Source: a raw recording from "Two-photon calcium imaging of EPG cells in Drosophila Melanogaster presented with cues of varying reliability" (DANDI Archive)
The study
The authors image EPG head-direction (compass) neurons in head-fixed Drosophila walking on an air-supported ball, with visual and/or wind cues, to ask how cue reliability shapes the head-direction signal and how cues are combined and learned.

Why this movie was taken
It is one of many recordings, not chosen for what it shows. An adult female (fly 68, 60D05/GCaMP7f) sees a bright stripe rotating in open loop, independent of her turns; its speed, direction and position are not in the file. Two-photon imaging of the protocerebral bridge, which runs across the frame; each half maps the full circle of directions. GCaMP7f brightens with calcium. Top: fluorescence. Bottom: rise above each pixel's 20th percentile; leftover brain movement also shows there. Mean of 12 planes, so depth is lost; 2 volumes averaged per frame, about 0.22 s apart, 0 to 29.88 s. Rigid motion correction, smoothing, fixed contrast; no bleaching correction stated. May be rotated or mirrored; scale not recorded. Recorded ball heading: nearly constant to 11 s, turning to about 13 s, little net change from 14 to 16 s, then large swings both ways from 17 s.

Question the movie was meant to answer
How does EPG activity across the bridge behave over time while the stripe rotates independently of the fly?

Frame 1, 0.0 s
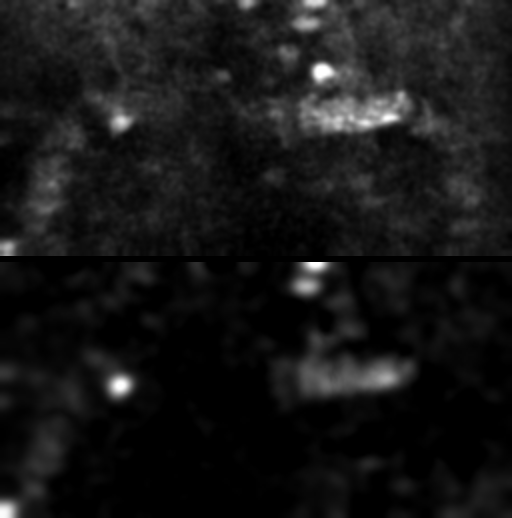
EPG compass neurons collect input in the ellipsoid body, where they form a ring, and send axons to the protocerebral bridge, filmed here. From other work, mutual excitation and broad inhibition let this network sustain a single bump of activity that represents heading. Each EPG neuron projects to one half of the bridge, so the bump appears twice, once per half, and the two copies shift in the same direction. Self-motion signals push the bump, while visual ring neurons, through inhibition, tether it to landmarks. Here the stripe moves regardless of the fly's turns, so the two inputs can disagree; the movie probes which one the bump follows.

At the start, the network already holds a localised bump. GCaMP7f reports high calcium in a continuous stretch of glomeruli on the medial side of one half, and this stretch also exceeds its own baseline. A weaker patch in the opposite lateral arm is about where the second copy should lie; its dimness may reflect tilt, depth or uneven expression. Most of the remaining bridge is quiet, as expected if inhibition confines activity. The compact bright spots beyond the bridge are probably EPG cell bodies or neurites, so I would not read them as heading.

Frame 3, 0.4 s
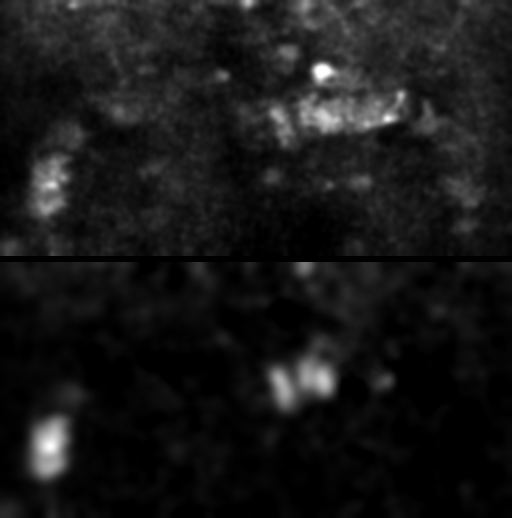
The EPG network now shows both copies of its bump clearly: one in glomeruli beside the midline, the other in the opposite lateral arm, consistent with each half of the bridge carrying the same heading estimate. The lateral copy brightens between the first two samples and then holds. Several compact spots vanish in that same step, too abruptly for independent calcium decay, so a brain shift probably distorted the first frame. That makes uneven expression a poor explanation for the second copy's earlier dimness.

The later change is smaller but more trustworthy. From 0.2 to 0.4 s, glomeruli farther from the midline lose activity above baseline while the innermost ones stay active, so the bump narrows toward the midline. GCaMP7f can decay at about this speed. Because the ball heading is nearly constant, the moving stripe may be pulling the bump through ring-neuron inhibition, but the lateral copy barely moves, so I would not call this tracking yet.

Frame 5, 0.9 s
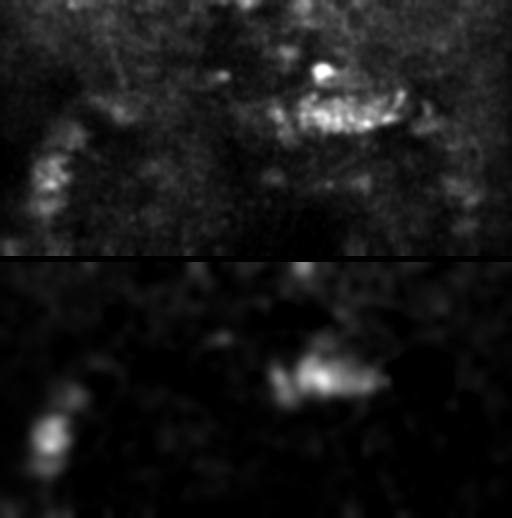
Both copies of the EPG bump now begin to shift the same way across the bridge, as expected when one heading estimate moves around the ring. Activity is almost steady until 0.7 s; then, within one sample, the medial copy spreads away from the midline into the neighbouring glomeruli while the innermost strip dims. In the opposite arm, the most lateral glomeruli dim and the next ones toward the midline brighten. The compact spots stay in place, so a brain shift is unlikely to explain these opposing gains and losses.

The medial copy broadens more than it jumps, probably because newly recruited neurons brighten before calcium and GCaMP7f signal clear from those left behind. With ball heading nearly constant, the stripe, through ring-neuron inhibition, is a plausible driver, but its position is unknown and internal drift remains possible. The earlier narrowing toward the midline ended in a short hold before this shift, so it may have been calcium clearing after the bump had settled beside the midline, rather than a movement of its own.

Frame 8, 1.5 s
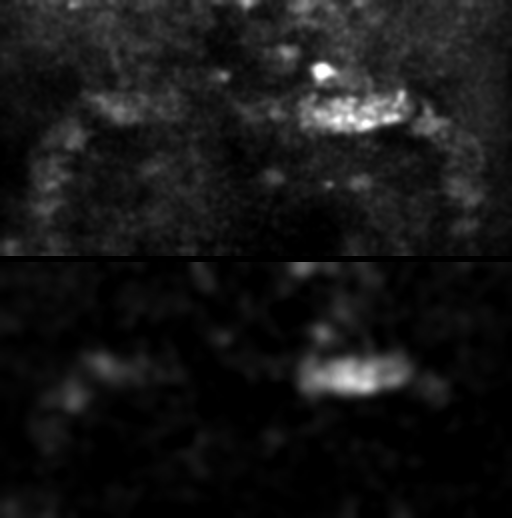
The EPG bump is now travelling, with both copies continuing the same-direction shift and their trailing sides clearing. In the half with the medial copy, the innermost strip fades by 1.3 s and is almost gone at 1.5 s, while the peak moves outward and the next lateral glomerulus begins to brighten. In the opposite arm, the lateral glomeruli hold until 1.1 s, then lose most of their excess activity as glomeruli nearer the midline gain it. Neurons left behind are probably silenced by inhibition, with the visible fade also limited by GCaMP7f decay.

Little ball turning accompanies this shift, so self-motion is an unlikely driver and a pull by the stripe is more plausible, although drift is still possible. The copy in the arm dims as it moves, while the other stays strong; the network probably has not weakened. Uneven expression or sampling among glomeruli, which I discounted earlier, could explain this mismatch.

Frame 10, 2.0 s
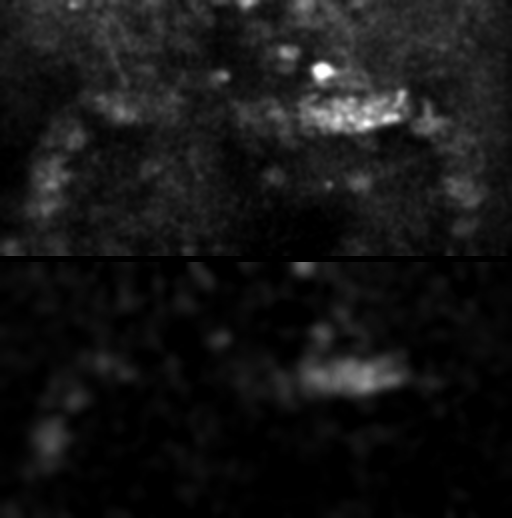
The EPG bump stops advancing and begins to slip back, weakening as it does so. By 1.7 s the newly recruited glomerulus on the outer flank of the strong copy has already faded, although the copy's core is still strong. At 2.0 s that core dims sharply and faint activity returns in the glomeruli beside the midline. In the opposite arm, the glomeruli nearer the midline fade while a more lateral one brightens, so both copies again shift the same way, now in reverse. This matched gain and loss argues against brain movement as the main cause.

The dimming probably reflects neurons in the old core losing drive before those on the other flank are fully recruited, with GCaMP7f blurring the handover. Ball heading is still nearly constant, so turning is not an obvious cause. The advance therefore ends after roughly a quarter of the ring, and the outer arm of the strong half stays silent, so the bump seems to turn back rather than run on around. A reversing stripe would do this. So might a one-way stripe that outruns the bump and then pulls it from the other side; drift or competing inputs remain possible.

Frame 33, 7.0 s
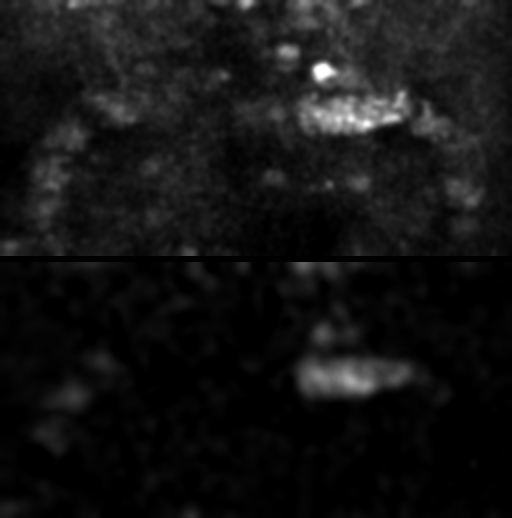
The EPG bump is still being sustained, but it repeats the same excursion over a limited part of its circuit, about once every 1.9 s, rather than sweeping on around the ring. Between 2.2 and 7.0 s both copies advance three times: the strong copy moves outward from beside the midline while its partner moves from the lateral arm toward the midline. Each advance takes about 1 s and covers roughly a quarter of the ring. The first two end in quicker returns, near 3.9 and 5.9 s; the third is under way at 7.0 s. Neurons on the advancing flank are probably recruited stepwise while inhibition silences those behind.

Ball heading is nearly constant, so turning is unlikely to set this rhythm, and its regularity weakens simple drift. A stripe that reverses or jumps would fit. Slow advance followed by quick return would also suit a one-way stripe that drags the bump until it slips back. The outer arm of the strong half stays almost silent during the returns, apart from a faint glow at its tip near 5.7 s, so an unseen wrap around the ring is unlikely, though not excluded.

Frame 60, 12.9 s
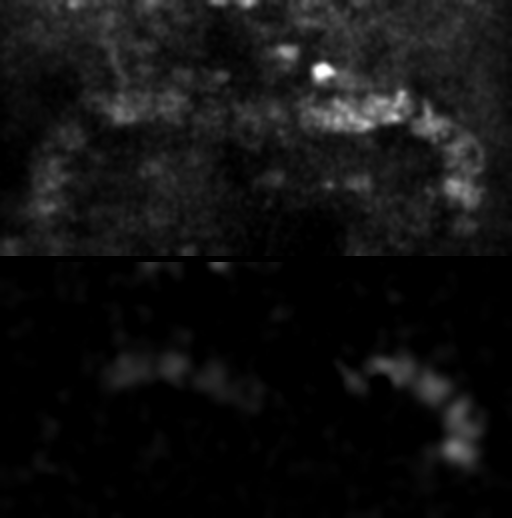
The EPG bump now breaks out of its limited range and crosses the bridge's wrap point, so my 7.0 s picture of confinement no longer holds. After one more return to the midline near 8 s, both copies advance without a break from 8.7 s: the strong copy runs into the outer arm of its half while its partner nears the midline. By 9.6 to 9.8 s activity concentrates at that arm's lateral end while glomeruli around the midline and at the opposite lateral end light up. This fits a bump passing the edge of each half and re-entering at its other end, because the bridge unrolls a ring. By 10.9 s it is back in the outer arm, probably by reversing, since activity spreads inward from the arm's tip. It crosses again by 11.8 s, and by 12.9 s has a similar layout to 10.9 s, but weaker; weak activity spread across the bridge at 12.6 s hides which way it went.

Ball heading is still nearly constant during the breakout, so turning cannot easily explain it, and a visual pull or internal drift is more plausible. Turning begins only after 11 s, around the second crossing, and may contribute to the weakening then. The medial glomeruli's remaining fluorescence is largely baseline.

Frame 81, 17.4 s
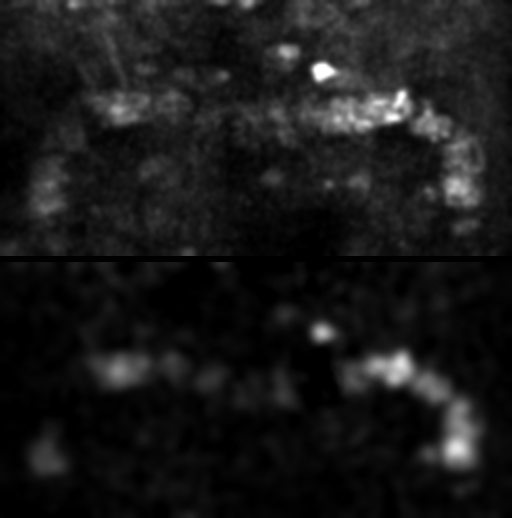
The EPG bump first repeats its swing across the wrap point, then makes a full circuit in one direction. It moves from the outer arm of the strong-copy half at 13.1 s to the re-entry sites beside the midline and at the opposite lateral end by 14.0 s, and is back in the arm by 14.8 s. At 15.5 s weak activity straddles the wrap again, but this time the bump goes on. By 15.9 s it is beside the midline with its partner at the opposite lateral end. It then moves outward in one half and midline-ward in the other, fading almost to nothing near 16.1 s, and nears the wrap again by 17.4 s. The crossing comes with little net ball turning, which favours the stripe as the driver, though drift remains possible. The second half of the circuit overlaps a turn of about 450° between 16 and 17 s, so self-motion may help there.

Summed bridge activity rises roughly fourfold between 16.1 and 17.0 s, then spreads along the arm as medial glomeruli fade, probably because GCaMP7f lingers during fast travel. The surge coincides with that turn, so increased walking drive is a likely cause; elsewhere EPG bump amplitude rises with rotational speed (PMC9729112). A compact spot beyond the bridge brightens from about 16.8 s, consistent with an active EPG cell body or neurite.

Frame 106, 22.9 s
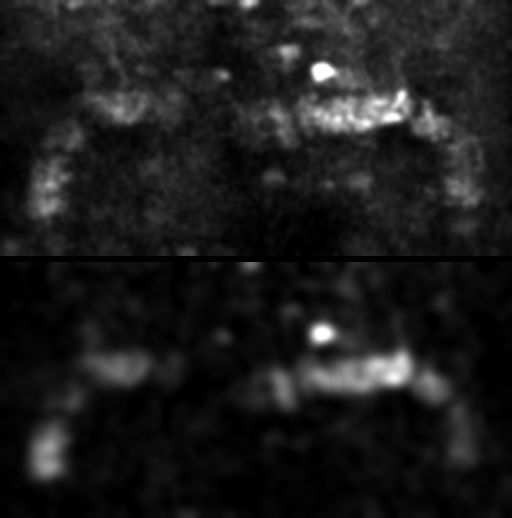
The EPG bump now completes a whole circuit in one direction in about 2 s. A weak, smeared shift at 17.7 to 18.1 s first leaves it back in the outer half of the strong-copy side. At 18.8 s the strong copy reaches into the outer arm; by 19.4 to 19.6 s it has crossed the wrap point, sitting beside the midline with its partner at the opposite lateral end. It then moves outward from glomerulus to glomerulus and is in the outer arm again by 20.7 to 20.9 s. A second outward sweep runs from about 21.4 to 22.2 s and holds until 22.7 s. At 22.9 s the innermost strip and opposite lateral end light up again while the old positions dim but persist. Losing neurons are probably being silenced as others are recruited. The fainter arm tip at 22.9 s favours a slip back; at 21.2 s, when that arm was active, a rapid wrap is equally possible.

Both outward sweeps run the same way, although the ball turned strongly one way from 19 to 20 s and the other way from 21 to 22 s. Turning is therefore unlikely to set their direction, which favours the stripe. Summed activity nearly halves whenever the bump is beside the midline, so bump strength is partly position-dependent, yet it stays above its 12 to 16 s level.

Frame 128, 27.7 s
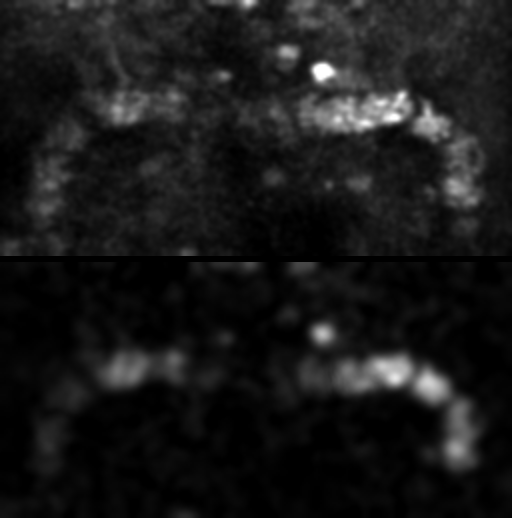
The EPG bump makes one more limited sweep, then travels to the bridge's wrap point, where it smears before moving on. It holds beside the midline from 23.1 to 23.8 s, shifts outward by 24.2 to 24.6 s, and is back by 25.1 s. From 25.7 to 26.6 s the strong copy travels outward into its arm while its partner moves from the opposite lateral end toward the midline. From 26.8 s activity is spread along the bridge; by 27.3 to 27.5 s glomeruli beside the midline and at the opposite lateral end are active again, while the first arm's tip stays lit. At 27.7 s those re-entry sites dim together and the bump's layout resembles 26.6 s. Either direction would need about half a circuit in one sample. Moving on outward from beside the midline repeats the earlier sweeps and is slightly shorter, so it is at least as likely as falling back. The lingering tip activity could be slow GCaMP7f decay or two positions briefly competing.

The ball turned by about 800° from 23 to 24 s, but showed little net turning from 26 to 27 s, so turning is not an obvious driver of this last crossing. Activity peaks near 26.2 to 26.4 s and weakens around the wrap, but the same outer glomeruli are dimmer at 27.7 s, so position alone cannot explain bump strength; GCaMP7f may still be rising.

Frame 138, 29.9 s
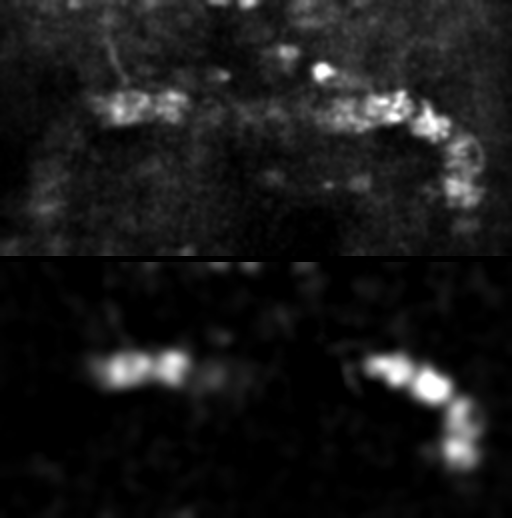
The EPG bump crosses the bridge's wrap point once more, and this time comes back the way it went. Both copies strengthen at 28.1 s in the outer arm of one half and near the midline side of the other, and hold to 28.4 s. By 28.8 s glomeruli beside the midline and at the opposite lateral end have lit up; by 29.2 s the old positions are silent except the first arm's tip, so the bump straddles the wrap. At 29.4 s the re-entry sites dim as activity spreads back from that tip, and by 29.9 s nearly the earlier layout is restored.

This return is stepwise: the arm relights from its tip inward and the glomeruli nearer the midline come last, which argues for a reversal rather than a completed circuit. The network probably shifts excitation between neighbouring neurons on the ring while inhibition silences the rest. A reversing stripe, or a one-way stripe that has outrun the bump, could drive it; turning cannot be judged, because the heading values end at 27 s. The bump outlasts every shift, but it does not keep circling in one direction, and whether it follows the stripe remains unresolved.

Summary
From other work, EPG neurons use mutual excitation and broad inhibition to hold one bump of activity that represents heading, copied into each half of the bridge. Ring neurons can anchor it to landmarks, and self-motion signals shift it. Here the network holds a recognisable bump almost throughout, with two copies moving the same way. The whole pattern repeats about every 1.9 s from start to end. Until 8.5 s each cycle is a slow advance over roughly a quarter of the ring and a quicker return, with ball heading nearly constant. At 8.7 to 9.8 s, still without turning, the bump runs on through the bridge's wrap point, and until 15 s it swings back and forth across that point, weakening after 12 s. It then makes two whole circuits in the same direction, at 15.3 to 17.4 s and 18.8 to 20.9 s, with a weak smeared shift between them. Activity more than doubles from about 16.5 s. Large sweeps follow, ending in a clear reversal across the wrap from 29.2 to 29.9 s.

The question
Partly. While the stripe rotates, EPG activity stays a localised bump pulled forward once every 1.9 s. Most advances run in one direction, but most cycles end in a return instead of a completed turn, so the bump usually does not keep up. The rhythm persists through steady heading, little net turning (14 to 16 s) and large swings, and two sweeps run the same way during opposite turns, so the fly's turning is unlikely to set it. In another open-loop recording from the same fly the bump circles steadily the other way about every 11.5 s; another fly (66) shows a 3.8 s rhythm, and a closed-loop recording shows no clear short rhythm. A periodic visual drive is therefore the best explanation. If one cycle is one stripe turn, the stripe moves at about 190° per second, far faster than the 18° per second used in related work (PMC9729112), and a bump that is dragged and then slips would be expected. Some quick handovers, at 21.2 and 27.7 s, could be wraps or returns. Without stripe position, tracking, lag and gain remain unresolved.

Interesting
1. The same fly's bump circles smoothly in a slow recording but mostly swings and slips at 1.9 s. This could show the speed limit of visual control over the ring attractor. The rhythm and its contrast with the slow recording are clear; the stripe as its cause is well supported but not shown. Compare bump phase with the stripe log over a series of speeds, and repeat in darkness.

2. Summed activity across the bridge rises more than twofold from about 16.5 s, as large ball swings begin, without a change in rhythm. Walking or arousal may raise bump strength separately from its timing; amplitude rises with rotational speed elsewhere (PMC9729112). The rise is clear, although within each cycle activity also depends on bump position and the brightest glomeruli reach the display limit. Relate summed activity to walking speed at matched bump positions.

3. The compact spot beyond the bridge barely follows the 1.9 s cycle. It is bright around 7 to 9 s and from 17 to 26 s, and silent from about 12 to 16 s, roughly following overall bridge activity. A cell body that integrates calcium slowly, or tuning to the headings then in use, could explain this. Confidence is low, because depth changes can mimic it. Correlate it with bridge activity in separate planes, then trace it.

